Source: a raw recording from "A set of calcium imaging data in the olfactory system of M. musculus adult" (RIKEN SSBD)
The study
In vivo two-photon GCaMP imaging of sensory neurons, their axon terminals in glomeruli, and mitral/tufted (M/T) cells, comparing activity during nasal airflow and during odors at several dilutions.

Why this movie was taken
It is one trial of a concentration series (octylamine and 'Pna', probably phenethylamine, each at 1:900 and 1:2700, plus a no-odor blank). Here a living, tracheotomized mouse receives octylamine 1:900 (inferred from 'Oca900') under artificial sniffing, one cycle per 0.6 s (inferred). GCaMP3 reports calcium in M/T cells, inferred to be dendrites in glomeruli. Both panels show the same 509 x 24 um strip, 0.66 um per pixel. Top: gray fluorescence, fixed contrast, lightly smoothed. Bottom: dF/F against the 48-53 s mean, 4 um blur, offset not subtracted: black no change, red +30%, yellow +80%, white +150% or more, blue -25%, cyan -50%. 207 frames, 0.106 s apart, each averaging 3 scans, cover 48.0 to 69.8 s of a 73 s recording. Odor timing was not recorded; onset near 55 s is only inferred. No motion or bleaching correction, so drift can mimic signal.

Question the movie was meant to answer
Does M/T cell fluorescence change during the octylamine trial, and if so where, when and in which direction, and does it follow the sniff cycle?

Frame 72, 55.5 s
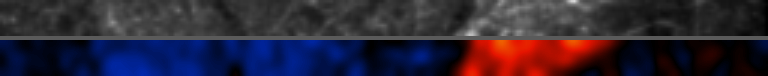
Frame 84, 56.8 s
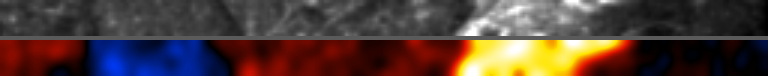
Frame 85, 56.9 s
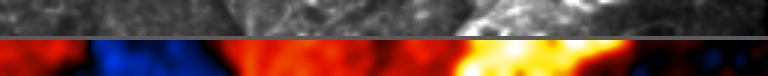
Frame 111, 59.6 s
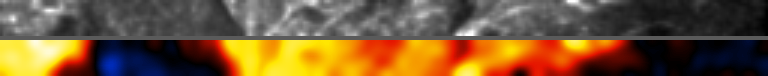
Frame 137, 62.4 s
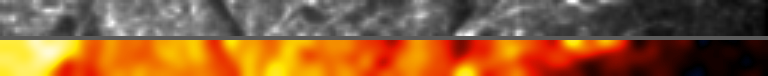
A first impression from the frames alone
The first glomerulus to respond is also the first to stop, the reverse of what simple odor build-up and clearance predict. Seen: the first-excited M/T tufts jump at 55.5 s, sag while the odor is probably still on, and are nearly back to baseline by about 63.3 s. Central and near-end tufts, recruited 1-3 s later, stay strongly raised for several more seconds, and the central ones still pulse at 69.6 s. Established: if odor rises and falls slowly in the mucus and glomeruli differ only in receptor sensitivity, the earliest recruited should be the most sensitive and so the last to switch off. Inference: glomerulus-specific kinetics are needed here. Candidates are fast receptor desensitization, presynaptic inhibition of the strongly driven axons, active inhibition of these tufts, or slow ligand unbinding and sorption in the late group. Lingering odor alone does not explain the order.

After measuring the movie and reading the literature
First glomerulus to respond stops first
In one mouse, in all four odor trials, the patch of the smell map that switched on first also switched off first, while a patch that joined later stayed active for one to seven seconds more, so a shared rise and fall of odor read out in a fixed way cannot explain the order.

Three tests that would decide the cause cannot be run here: recorded odor timing, receptor-axon calcium and drug block. The cause is therefore inferred; the order is seen.

A very sensitive glomerulus should turn on first as odor builds up and off last as it clears. Instead, in 4 of 4 odor trials from one mouse, the first territory to light up is off before the near-end territory that joins later; the blank shows neither. In octylamine 1:900 the first territory jumps at 55.5 s to +1.8 dF/F, sags, and falls to half within 1.3 s of the likely odor end; the near-end one takes 7.1 s. The gap in fall time is 5.8, 4.6, 3.6 and 1.3 s over the four trials. The central territory clearly outlasts the first in the two octylamine trials only.

The odor end is an inference: a right-edge transient comes 5.8-5.9 s after onset in all four trials, and two weak blank steps are 6.0 s apart.

Processing does not make the order. Tissue texture is retained and drift is at most a pixel; undoing or keeping the display gamma changes half-times by about 0.2 s or less; all 20 bins of the near-end territory and 35 of 36 of the first agree. The excerpt ends early, so late durations are minimum values.

The inference that glomerulus-specific kinetics are needed is supported against the simplest model: the territories trace a loop against each other in 4 of 4 trials, and a shared odor with fixed readouts fits poorly. Which glomerulus is special is not settled. A shared lingering odor with adaptation in the first glomerulus leaves 4% of its variance unexplained in every trial; a slower odor for the late territory without adaptation leaves 8-20%; combining them barely helps. This went against my initial view that adaptation explains only the sag. Against adaptation alone, the near-end signal stays flat or rises while the first collapses in both octylamine trials, and the central territory at 1:2700 begins after the likely odor end. Inhibition from G2/G3 is unlikely, since G4 stops sooner with Pna when they are near baseline.

So lingering odor alone is excluded, but lingering odor plus adaptation is the leading account (about 50%), slow late-group kinetics next (30%).

The kind of diversity is known. PMC8059884 reports fast-return, prolonged and facilitating tuft input, with stronger adaptation in the most sensitive glomerulus; PMC6397951 maps glomeruli that stop quickly, persist or peak late. What remains is one explicit first-on, first-off pairing for two amines. The source paper could not be read.

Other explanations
1. Late-group slowness (about 30%): local uptake/release, slow receptors or slow bulb recruitment, with G4 following the pulse. For: G1 stays up while G4 collapses in 2 octylamine trials; G3 at 1:900 keeps its odor sniff phase afterwards (94 vs 98 deg; 3 deg before). Against: separate washout without adaptation leaves 8-20% of G4 unexplained versus 4%; adding it to adaptation barely improves the fit. Fits do not separate the two; both may act.
2. Late glomeruli inhibit G4 (5%). Against: with Pna, G2/G3 are near baseline yet G4 stops sooner. G1 as the inhibitor is not excluded.
3. Release from inhibition as the main cause of late activity (10%). For: G2 is suppressed about -0.2 in octylamine; G2/G3 rise after the mark at 1:2700. Against: G1 shows no clear suppression, and G3 at 1:900 is excited during odor.
4. Focus, motion, bleaching, clipping, display processing (under 3%). Against: checks and the blank.
5. Shared odor with fixed monotonic readouts (under 3%). Against: inverted order and loops, 4 of 4. This excludes lingering odor alone, not lingering odor with adaptation.

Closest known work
Nearest: PMC8059884 (opened), glutamate on M/T tufts. Same: for one odor, glomeruli that return fast, persist after offset, or build slowly; in an awake example the most sensitive glomerulus adapts more at high concentration while others facilitate. Differs: glutamate, other odors; no on/off rank inversion in passages read.
PMC6397951 (opened): mouse bulb calcium maps. Same: glomeruli that decline quickly after odor end, persist, or peak long after. Differs: mixed cell types; first onset not paired with first offset in passages read.
PMC13066794 (opened): M/T glomeruli show distinct ON and OFF ensembles lasting seconds. Differs: no on/off rank in passages read.
PMC8474650 (opened): adaptation of M/T output is heterogeneous. PMC11908152: concentration and amplitude. PMC3610170: sniff-driven M/T dynamics, habituation. PMC6768483, PMC5890244 (opened): nothing on offset order in passages read. PMC6666444: unavailable.
Left as new: only the explicit first-on/first-off pairing for amines at two dilutions.

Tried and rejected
Results against my first reading: I had held that adaptation explains the sag but not the stop, and favoured slow late glomeruli. A check fitted both; adaptation with one shared lingering odor does as well or better, so I withdrew that claim and lowered the novel case. Unequal dose shifts in off-time no longer discriminate.
Other adverse results: one of 36 G4 bins stays high; G4 keeps +0.21 in 1:900; the on/off gap is only 1.3 s in Pna 1:2700; G3's late signal is weak with Pna; blank steps at the edge are weak.
Rejected: focus or motion, clipping and repeats, gamma display (half-times move about 0.2 s or less).
Processing: 3-scan averaging and sniff averaging blur about 0.3-0.6 s, below the 1.3-5.8 s gaps. Unsubtracted offset scales amplitudes, not half-times. The excerpt (to 69.8 of 73 s) hides late offsets, making late durations minimum values. Gray panel used, not the blurred color panel.
Box-integrator fits: decay G4 0.2-2.0, G1 2.0-9.4 s; some rises at limits, rough only. The motion step failed in a check and was redone in a check.

